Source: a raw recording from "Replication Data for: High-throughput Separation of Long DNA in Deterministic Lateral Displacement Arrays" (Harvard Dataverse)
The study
The authors pump stained, purified DNA by pressure through PDMS pillar arrays designed to shift larger objects sideways (deterministic lateral displacement), varying DNA length, concentration and flow speed. There are no cells or enzymes.

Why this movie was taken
It is one of a set mixing phage lambda DNA (48.5 kbp) at three concentrations with a fixed 100 µg/mL ladder of short DNA (0.25-10 kbp), each at several pressures. Here lambda is at 230 µg/mL, the highest, at 100 mbar (about 870 µm/s in the gaps), in 1x TE with Pluronic. The view is the array outlet; sample enters the array along one side, beside DNA-free buffer. Two panels show the same region simultaneously, not registered: left lambda (YOYO-1), right ladder (YOYO-3). Sides, dyes and right-to-left flow are inferred; bleed-through is uncorrected. Pillars (pitch about 18 µm, gaps 2.8 µm) are unstained. Widefield, 10x, 1.6 µm/pixel; 220 consecutive frames 51.7 ms apart, 24.27-35.60 s of a 60 s recording; flow start unknown. Exposure is 50 ms, so moving DNA is blurred and apparent pattern motion may be aliased. Contrast is fixed per panel, gamma 0.7; brightness is not comparable between panels.

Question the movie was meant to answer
Where across the array width do the long and short DNA leave at this concentration and flow speed, and is the distribution steady over time?

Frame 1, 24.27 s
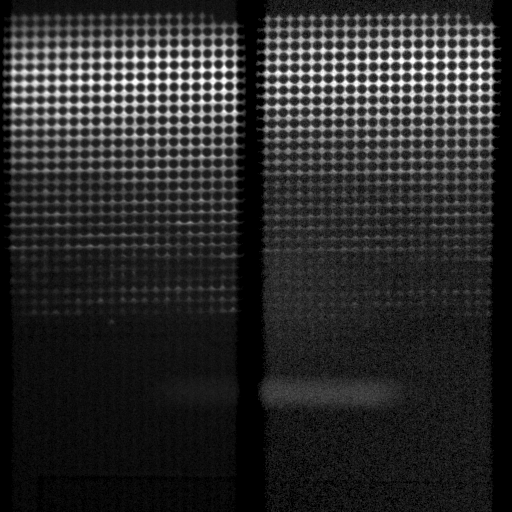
The system is a crowded DNA solution driven through a pillar array that sorts by size. In deterministic lateral displacement, small objects follow the streamlines as they weave between pillars, while objects above a critical size are bumped sideways at each row. Coiled lambda DNA is expected to bump more readily than the 0.25-10 kbp ladder, but fast flow can stretch it and reduce its effective size. In related work lambda at 400 µg/mL was about four times its overlap concentration [PMC10893274], so at 230 µg/mL the coils should still overlap and can push and drag one another, and perhaps the ladder too.

At this moment both populations crowd the sample side. Lambda is densest around the sixth and seventh lanes from that edge, then thins into streaks along the lanes that reach to about two lanes from the array's far edge; most of the dark area beyond lies outside the pillars, so little lambda-free buffer is left. One lambda spot sits a lane beyond the streaks. The ladder panel peaks in nearly the same lanes but is relatively stronger in the few lanes nearest the sample edge, so the short DNA is probably displaced slightly less. Farther out it is a near-constant fraction of the lambda signal, as bleed-through would give. Molecules smear over up to two pillar spacings per exposure, so the streaks report crowded flow lanes, not single chains. One frame cannot show steadiness. The diffuse bar beyond the pillars is probably stray light.

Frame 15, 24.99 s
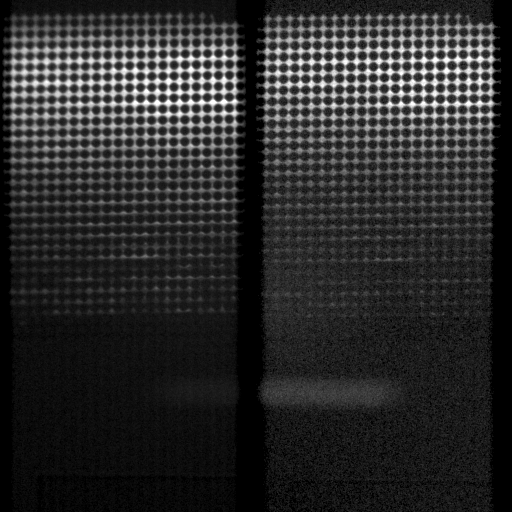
The dense DNA stream is not holding a fixed lateral position. At the upstream end the lambda maximum moves about two lanes toward the buffer, starting around 24.6 s, while lanes nearer the sample-side edge dim downstream, so the dense band now lies slightly oblique. The newly bright lane fills from upstream and lengthens at roughly 300 µm/s. Dense DNA therefore needs more than a second to cross this view, and flow has probably carried in a stretch of stream with a different lateral profile.

The ladder's peak tilts the same way. Either crowded lambda drags the short DNA along, or bleed-through copies its pattern. In the dilute fringe, streaks fade from some lanes and brighten in others nearer the buffer, yet the edge of the continuous DNA field stays put. In other pillar arrays, concentrated lambda forms waves of concentration and stretching [PMC10603618], including in arrays meant to sort DNA, where these waves disturb the sorting [PMC10893274]. Elastic stress of that kind could explain this wandering, but a fluctuating feed could too.

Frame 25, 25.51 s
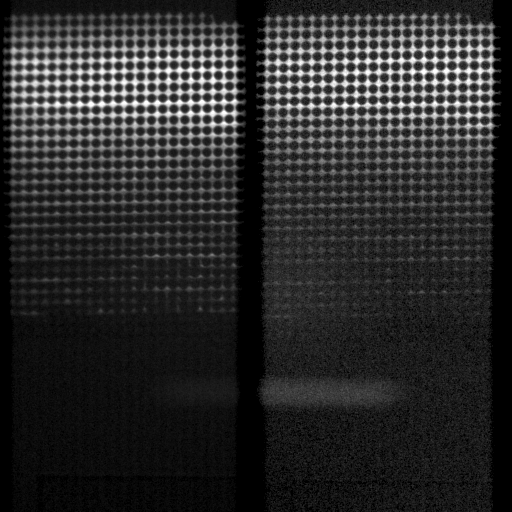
The lambda-rich stream is still shifting toward the buffer, and the shift is spreading downstream. Lanes that were densest only at the upstream end at 24.99 s are now bright over most of the view, while upstream the dense band reaches about one or two lanes further out. The band stays oblique, so the distribution has not settled.

In the dilute fringe, one lambda streak moves downstream about 40% of the view in 0.26 s, roughly 550 µm/s, supporting the inferred flow direction. The dense edge advances more slowly, near 300 µm/s. Greater resistance where lambda coils overlap could slow it, though different lanes may also offer different paths between the pillars; a changing feed remains a possible source of the shift.

The ladder's dense band widens in step, so separation remains poor, with bleed-through unresolved. The outer edge of the continuous DNA field holds its lane.

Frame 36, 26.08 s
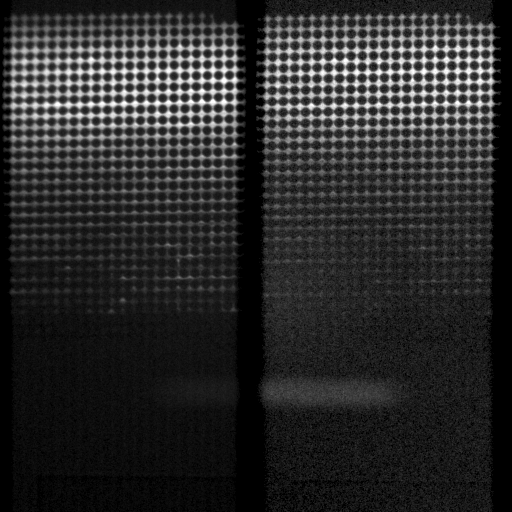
The outward shift of the dense lambda stream has stopped growing upstream and is now being carried downstream. At the upstream end the lambda maximum keeps its lane, but the three or so lanes just outside it dim by up to a quarter, while downstream the same maximum and the lane beside it fill in. The band therefore becomes less oblique. That one lane stays rich as DNA streams through it, so a fairly long stretch of displaced DNA is passing rather than a brief pulse. Single lambda-rich streaks in the fringe still cover about 50-60 µm in 0.1 s, so flow has not stalled.

Meanwhile the downstream fringe thins and its outermost usual lane becomes patchier. Near mid-fringe, a short bright link spans neighbouring lanes, probably lambda crossing between rows or briefly caught on a pillar.

The ladder panel repeats even individual lambda streaks at matching positions, in both this frame and the last. That favours bleed-through, at least in the fringe, although shared dye or ladder carried with lambda could do the same, so the ladder's true outer limit remains uncertain.

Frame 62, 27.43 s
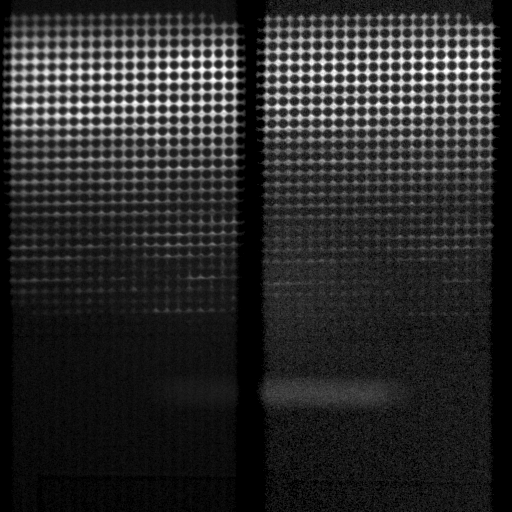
The outward displacement has passed down the stream, and the upstream end is returning toward the sample side. The dense maximum stays about three lanes out downstream, where the lanes just beyond it gain a little, fed by lambda that entered those lanes upstream near 26.5 s. At the upstream end the maximum drops back by about three lanes around 27.2 s. The downstream part lags by roughly the second or so that dense DNA takes to cross the view, so one carried sequence explains both ends.

In the fringe, lambda arrives in bursts: streaks fill the upstream half around 26.75 s, fade, and a new group enters by 27.2 s and spreads downstream at about 500 µm/s. Uneven feed or crowded, stretched chains releasing intermittently could both do this. The outer edge of the continuous field keeps its lane, although two faint lambda traces cross one lane beyond it. The ladder signal repeats these changes, leaving separation poor and bleed-through unresolved.

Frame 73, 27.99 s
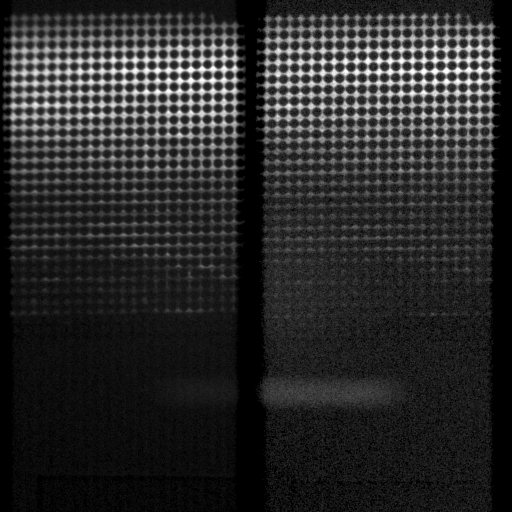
The dense lambda stream is swinging back toward the sample side as the long displaced stretch leaves. The outer dense lane that had stayed rich since about 24.6 s now loses lambda from upstream to mid-view, and the maximum there lies about three lanes nearer the sample side. Downstream the maximum is still out at the old lane, while lanes nearer the sample side dim. The tilt has therefore reversed since 24.99 s. The intermediate lanes beyond the dense edge hold nearly the same DNA upstream and lose a little at mid-view, so the return is a carried change of profile, with no clear sign of general mixing across rows.

In the fringe, the earlier lambda group travels downstream by about 27.7 s at roughly 400-500 µm/s and then fades, before short new streaks enter upstream by 27.99 s. Delivery there remains intermittent, while the edge of the continuous field holds. The ladder panel shows the same swing and faintly echoes the newest streak, again consistent with bleed-through.

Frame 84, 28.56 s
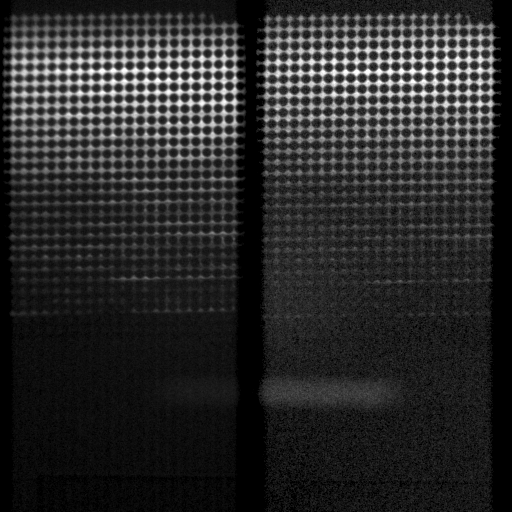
The lambda-rich stream is swinging again, and its tilt has returned to that of 24.99 s. Downstream, the lanes toward the sample side refill while the buffer-side lanes of the dense band dim. Upstream, the dense band thickens by about one or two lanes toward the buffer. The inward return seen upstream at 27.99 s has therefore reached the downstream end just as another outward shift begins upstream, which fits lateral disturbances carried with the flow better than steady remixing in place. An uneven feed or elastic stress among overlapping chains could start them.

In the outer fringe, one lambda streak enters near 28.1 s and lengthens downstream along a single lane at roughly 450 µm/s. It spans roughly 200 µm, about ten times a stained lambda's contour length, so it is probably a train of chains, fed continuously into that lane. The outer edge of the continuous field holds. The ladder panel repeats this streak and the dense-band change, so separation remains unresolved.

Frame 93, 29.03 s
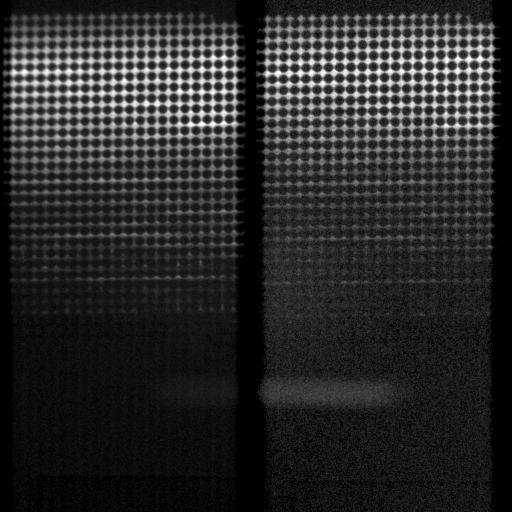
The dense lambda stream is swinging outward again, and DNA is now entering a lane beyond its recent edge. From about 28.75 s this lane brightens at the upstream end, then the bright segment lengthens downstream to about five pillars by 29.03 s, at roughly 340 µm/s. The downstream end still has its maximum near the sample side, so the band becomes more oblique. This supports disturbances originating upstream and travelling with the flow. The segment advances more slowly than fringe trains, as it would if overlapping chains make the dense stream more viscous. Its abrupt edge does not need crowding to hold the DNA together: in dilute solution lambda diffuses only about 1 µm in a second, far less than a lane's width, so without flow or bumping chains stay in their lane.

In the fringe, the long lambda train reaches the downstream end by about 28.87 s, at roughly 400-450 µm/s, while fainter DNA keeps arriving behind it. Another lane fills at a similar speed. The outer edge of the continuous field still holds. The ladder panel repeats the new edge segment, leaving separation poor and bleed-through unresolved.

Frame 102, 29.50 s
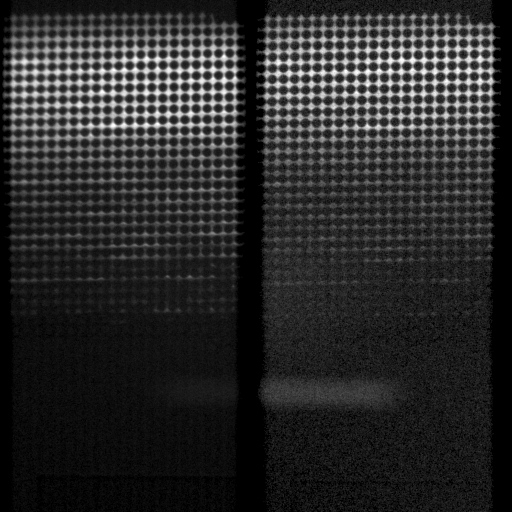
The dense lambda edge now behaves like a finite parcel riding downstream. The DNA-rich segment that entered the outer lane of the dense band extends from about five pillars to thirteen, at roughly 330 µm/s, while its upstream part dims after about 29.2 s, leaving it brightest near mid-view. Upstream, the lambda maximum has returned several lanes toward the sample side behind it, so the outward swing is already relaxing there as its effect passes downstream.

In the fringe, a new lambda group enters the outermost usual lane around 29.15 s and advances about 100 µm in 0.3 s. Its speed resembles the dense front's, but inner fringe lanes mostly carry lambda at about 450-500 µm/s, so dense DNA still travels more slowly than most of the fringe, as crowding would predict. The older train clears from upstream and breaks into pieces, so supply to each lane remains intermittent. Uneven feed or elastic stress upstream could release such parcels.

The continuous DNA field keeps its outer limit, while one compact lambda trace travels along the lane just beyond it. The ladder panel repeats both the parcel and the fringe streaks, so no independent ladder path is resolved.

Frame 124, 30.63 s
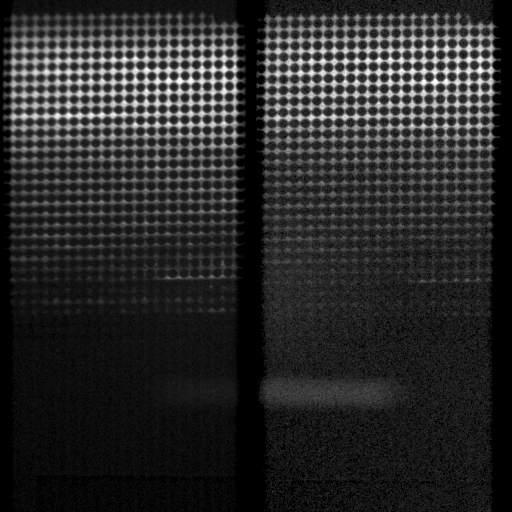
The dense lambda parcel has passed out of view, its edge has retreated, and a new outward swing is starting. The DNA-rich segment in the outermost dense lane slides downstream at about 330 µm/s and leaves between 29.86 and about 30.2 s. Behind it the sharp edge lies one lane nearer the sample side, and that inner edge is itself carried downstream, spanning the downstream half by 30.63 s. From about 30.4 s, the next one or two lanes toward the buffer refill upstream, so the band is oblique again. The repeated sequence strengthens the case for disturbances made upstream and carried through; elastic stress or an uneven feed could still generate them.

In the fringe, short lambda trains cross at about 450-600 µm/s, then several downstream lanes thin. By 30.43 s a new train enters the lane used by the long train at 28.56 s and grows to about seven pillars, suggesting some lanes are favoured. The compact trace beyond the usual outermost lane leaves downstream near 29.95 s, so a little lambda does get past the edge of the continuous field, which itself holds. The ladder panel repeats the new train, so separation remains unresolved.

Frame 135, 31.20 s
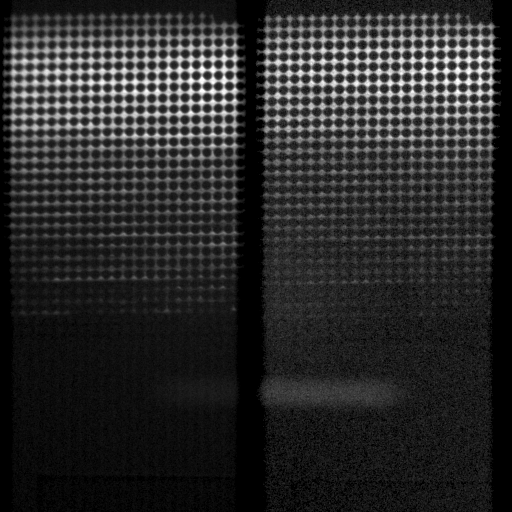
The outward swing that began upstream at 30.63 s has now travelled the length of the view, while a denser lambda parcel enters behind it. The old inner edge leaves downstream by about 30.9 s, and the dense band behind it reaches about one row further toward the buffer there. Upstream it reaches a row or two beyond that, so the band stays oblique. From about 31.0 s lambda also brightens upstream across many rows of the dense band, without clear depletion of the rows beside it. A purely sideways shift would not do this, so local DNA content probably varies along the flow as well, through uneven feed or chains bunching upstream.

In the fringe, the favoured lane's train advances about ten pillars, near 320 µm/s, and dims upstream. A short group in the outermost lane crosses faster, at roughly 550 µm/s, so lanes at this edge do not share one speed. The outer limit holds. The ladder panel repeats the upstream brightening and the favoured-lane train, so separation remains unresolved.

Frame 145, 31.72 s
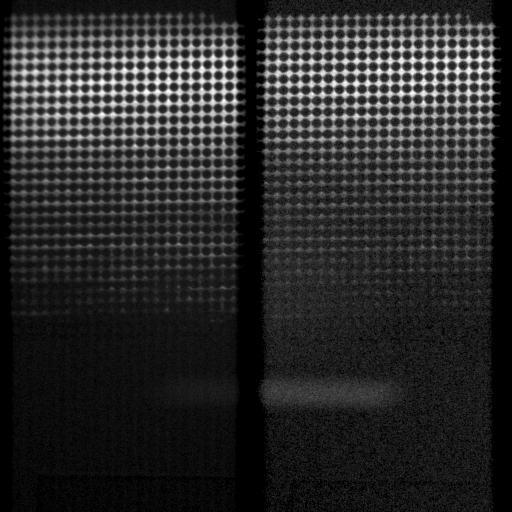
The denser lambda parcel has now travelled downstream, carrying the outward displacement with it. Along the buffer-side edge of the dense band, the bright front reaches nearly the downstream end, at very roughly 340 µm/s. The upstream lanes that were brightest at 31.20 s dim somewhat, so the dense DNA is more even along the flow. This supports my inference that DNA content varies along the stream as well as across it. Upstream, several intermediate lanes have gained lambda, so the dense edge fades more gradually there, probably because chains are redistributing between lanes or a differently shaped parcel is arriving.

In the fringe, the favoured-lane train thins, while new lambda streaks enter upstream in neighbouring lanes, some a row nearer the buffer. A compact trace also appears upstream just beyond the usual outermost lane, like the one that crossed there at about 29.5 s; such passages are too few to shift the edge of the continuous field. The ladder panel again follows the dense-band change, leaving separation unresolved and the distribution still unsteady.

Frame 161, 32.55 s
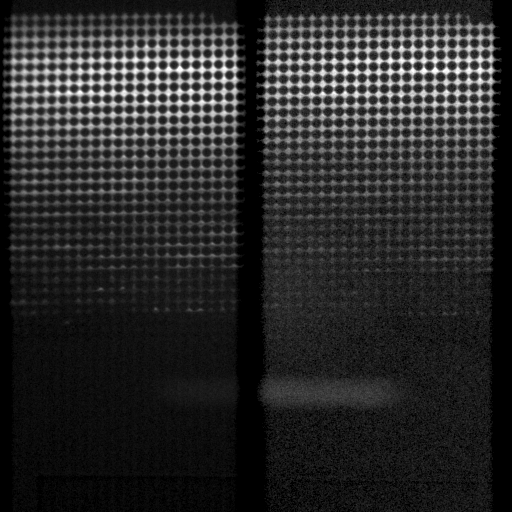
The dense lambda stream is now passing through a less sharply bounded state. The abrupt buffer-side step that spanned the downstream half at 31.72 s gives way to the gradual profile then seen upstream, while from about 31.88 s the central lanes brighten again upstream and stay dense there. This suggests that successive parcels differ in lateral profile as well as DNA content. Uneven feed or chains redistributing upstream could produce such variation.

One compact lambda trace, probably the one seen entering just beyond the fringe at 31.72 s, travels along that lane for about 240 µm at roughly 290 µm/s. It could be a single chain or a small cluster. Within the outermost usual lane, a bright lambda group enters over the upstream part and moves only at about 200-300 µm/s, slower than lambda in the inner fringe. Chains at this edge probably run close to pillars, where flow is slow, before joining faster streamlines.

The ladder panel echoes that group and the softened dense edge, so separation remains unresolved and the distribution unsteady.

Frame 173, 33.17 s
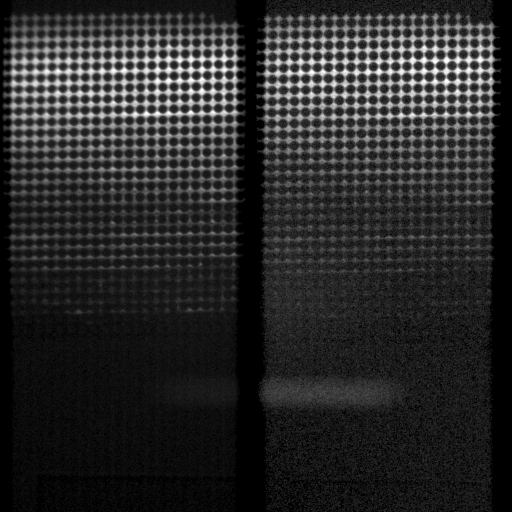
The dense lambda stream is regaining a sharp buffer-side boundary, but one lying nearer the sample side than before. From about 32.7 s lambda brightens upstream in one outer lane of the dense band, and this bright edge lengthens downstream to about ten pillars by 33.17 s, at roughly 320-350 µm/s. At the same time the two lanes just beyond it lose lambda upstream, so the edge is sharp partly because the DNA outside it is thinning. The downstream half keeps its gradual profile. The softened state at 32.55 s was therefore a passing stretch of stream, not progressive remixing. Outward swings began near 28.8, 30.4 and now 32.7 s; this uneven spacing argues weakly against a strictly periodic feed fluctuation, but leaves irregular feed or elastic stress among overlapping chains.

In the fringe, several inner lanes become more continuously filled. In the outermost usual lane, lambda groups move slowly upstream, near 250 µm/s, then speed up to about 370 µm/s downstream, as if chains leave slow paths beside the pillars. The compact trace beyond that lane leaves near 32.8 s, and another, fainter one follows it. The ladder panel repeats the new edge, so separation remains unresolved.

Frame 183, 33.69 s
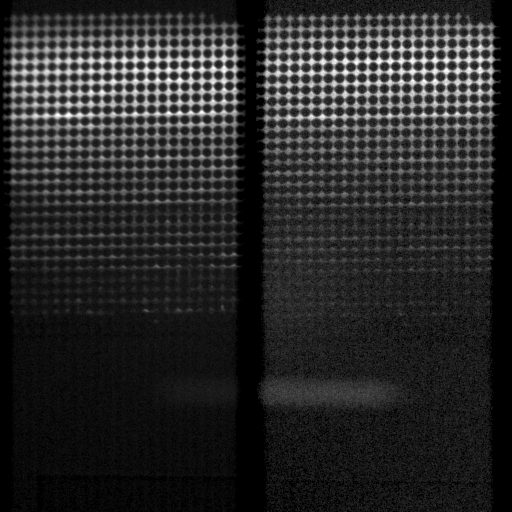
The lambda-rich edge now fills one outer lane of the dense band along nearly the whole view, so the buffer-side boundary is sharp from end to end. The front advances from about mid-view to within a few pillars of the downstream end, at roughly 300 µm/s, without dimming upstream until the last few frames. This parcel is therefore longer than the finite one of 29.50 s. The lanes beyond it keep losing lambda from the upstream end, so the stream as a whole is narrowing even while this lane is bright. The narrowing arrives from upstream, so less displaced DNA is probably being delivered; an irregular feed or a change in how far chains are bumped could both do that.

In the mid-fringe, a lambda train lengthens from about four pillars to nine or ten, near 300-400 µm/s. New streaks enter two outer lanes upstream. One lambda trace leaves the lane beyond the usual outermost one, and another spot follows along the same path, so this escape route is used repeatedly but sparsely. The ladder panel repeats the edge and the mid-fringe train, so separation remains unresolved.

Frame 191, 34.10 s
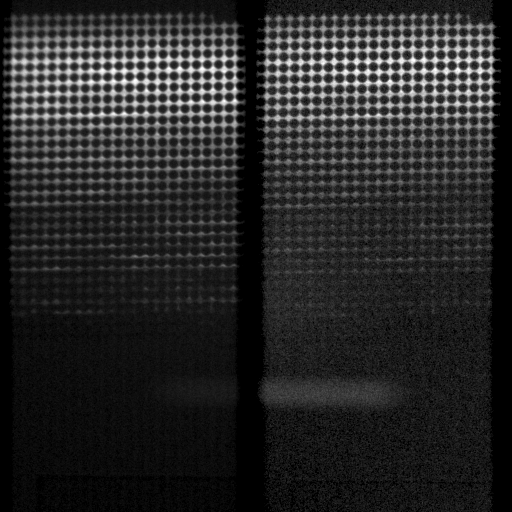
The lambda-rich parcel is now letting go of the outer dense lane from upstream, so its sharp edge is retreating toward the sample side. From about 33.8 s the next lane inward becomes the bright edge at the upstream end, and by 34.10 s the outer lane stays densest only over the downstream half or slightly more. The parcel's tail has thus followed its front. With the front entering near 32.7 s, this swing lasted about 1 s, implying a parcel some 300 µm or more long, again carried rather than remixed in place. Intermediate lanes beyond the edge continue to dim upstream, so the narrowing is not confined to this one lane. Irregular feed and elastic stress both remain possible.

In the fringe, one lambda train advances six to eight pillars, near 300 µm/s, while a compact group in the neighbouring lane moves at about 400 µm/s. Inner fringe lanes fill upstream as the outermost usual lane empties there, and the faint spot beyond it keeps moving downstream. The ladder panel repeats the retreat and the slower train, so separation remains unresolved.

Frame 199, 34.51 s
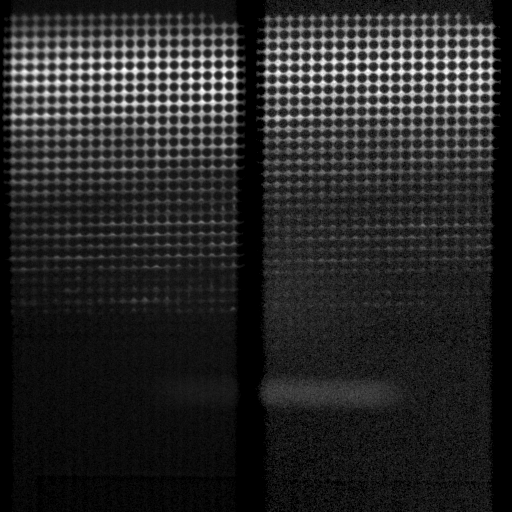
The lambda parcel's tail is still sliding downstream. Its bright outer lane now covers only about the last third of the view, its tail having moved six or seven pillars in 0.4 s, near 300 µm/s. This matches the front's speed, so the parcel crosses largely intact.

Behind it the stream is narrower. One intermediate lane, and faintly its inner neighbour, brightens from about 34.15 s and extends downstream at roughly 360 µm/s, but the lanes on either side of this pair dim, and the intermediate lanes together hold slightly less lambda than at 34.10 s. So a single lambda-rich lane has been carried in; DNA is not generally spreading over more rows. A separate streak of this kind within a thinning profile suggests that each lane's supply can change independently upstream.

In the fringe, an inner lane fills further downstream while an older mid-fringe train clears. The outermost usual lane loses its downstream group as a new spot enters upstream. The ladder panel follows the tail and the new streak, so separation remains unresolved.

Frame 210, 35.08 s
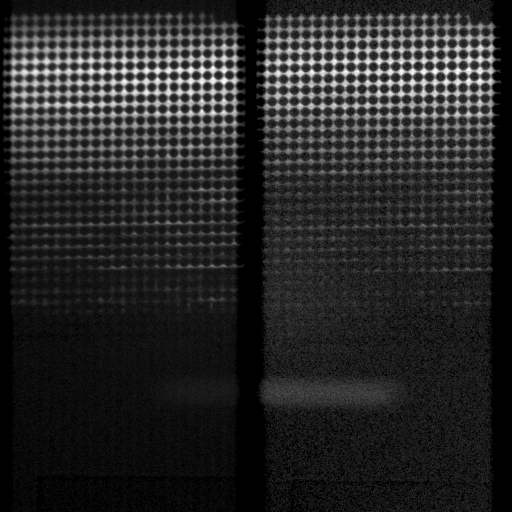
The lambda parcel has now left the view, and the narrower stretch of stream behind it fills the outlet. The parcel's bright outer lane is gone downstream by about 34.75 s, and the downstream edge of the dense band has stepped back about one lane. The one intermediate lane that filled at 34.51 s is carried along most of the view, but the intermediate lanes as a whole keep dimming downstream while they recover slightly upstream. Narrowing upstream has therefore reached the downstream end about a second later, as expected if it was carried in.

A new outward swing may be starting, but it is weak: upstream, one outer dense lane gains roughly 15% from about 34.6 s while the lanes just inside it lose some. Irregular feed and elastic stress still both fit.

In the fringe, a short lambda group crosses at roughly 400-450 µm/s, with a longer train entering behind it. A short bright link between inner lanes upstream suggests a chain crossing rows or caught on a pillar. The ladder panel repeats the intermediate streak and the train, so separation remains unresolved.

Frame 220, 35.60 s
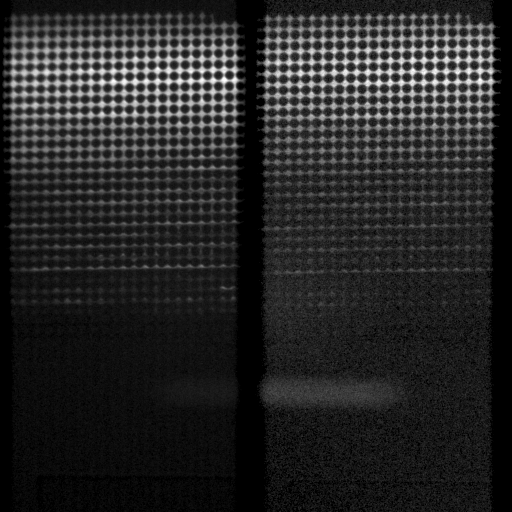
The weak outward swing is passing downstream and already relaxing upstream. The lambda that refilled one outer dense lane has moved to around mid-view, while upstream that lane dims again and the maximum stays in the central dense lanes. Beyond it the stream remains narrow. Upstream, total lambda signal is about 15% lower than through most of the recording, with the intermediate lanes down by roughly 30% but the lanes nearest the sample edge by only about 5%. Uniform fading of the light or dye would not do this, so less lambda is probably being delivered to the outer lanes.

In the fringe, the long train advances at roughly 470 µm/s until it spans nearly the whole view; it runs one lane nearer the sample side than the train of 30.63 s. A new compact streak enters just inside the outermost usual lane. One link between inner lanes stays at the same pillar from 35.08 to about 35.24 s while streaks pass, which suggests a chain briefly caught there rather than simply crossing.

Over these 11 s, lambda kept the same broad exit zone, but its peak wandered and its outer side thinned near the end. The ladder panel follows every change yet is weighted slightly toward the sample edge, so any separation is small; bleed-through prevents a firm verdict on the short DNA.

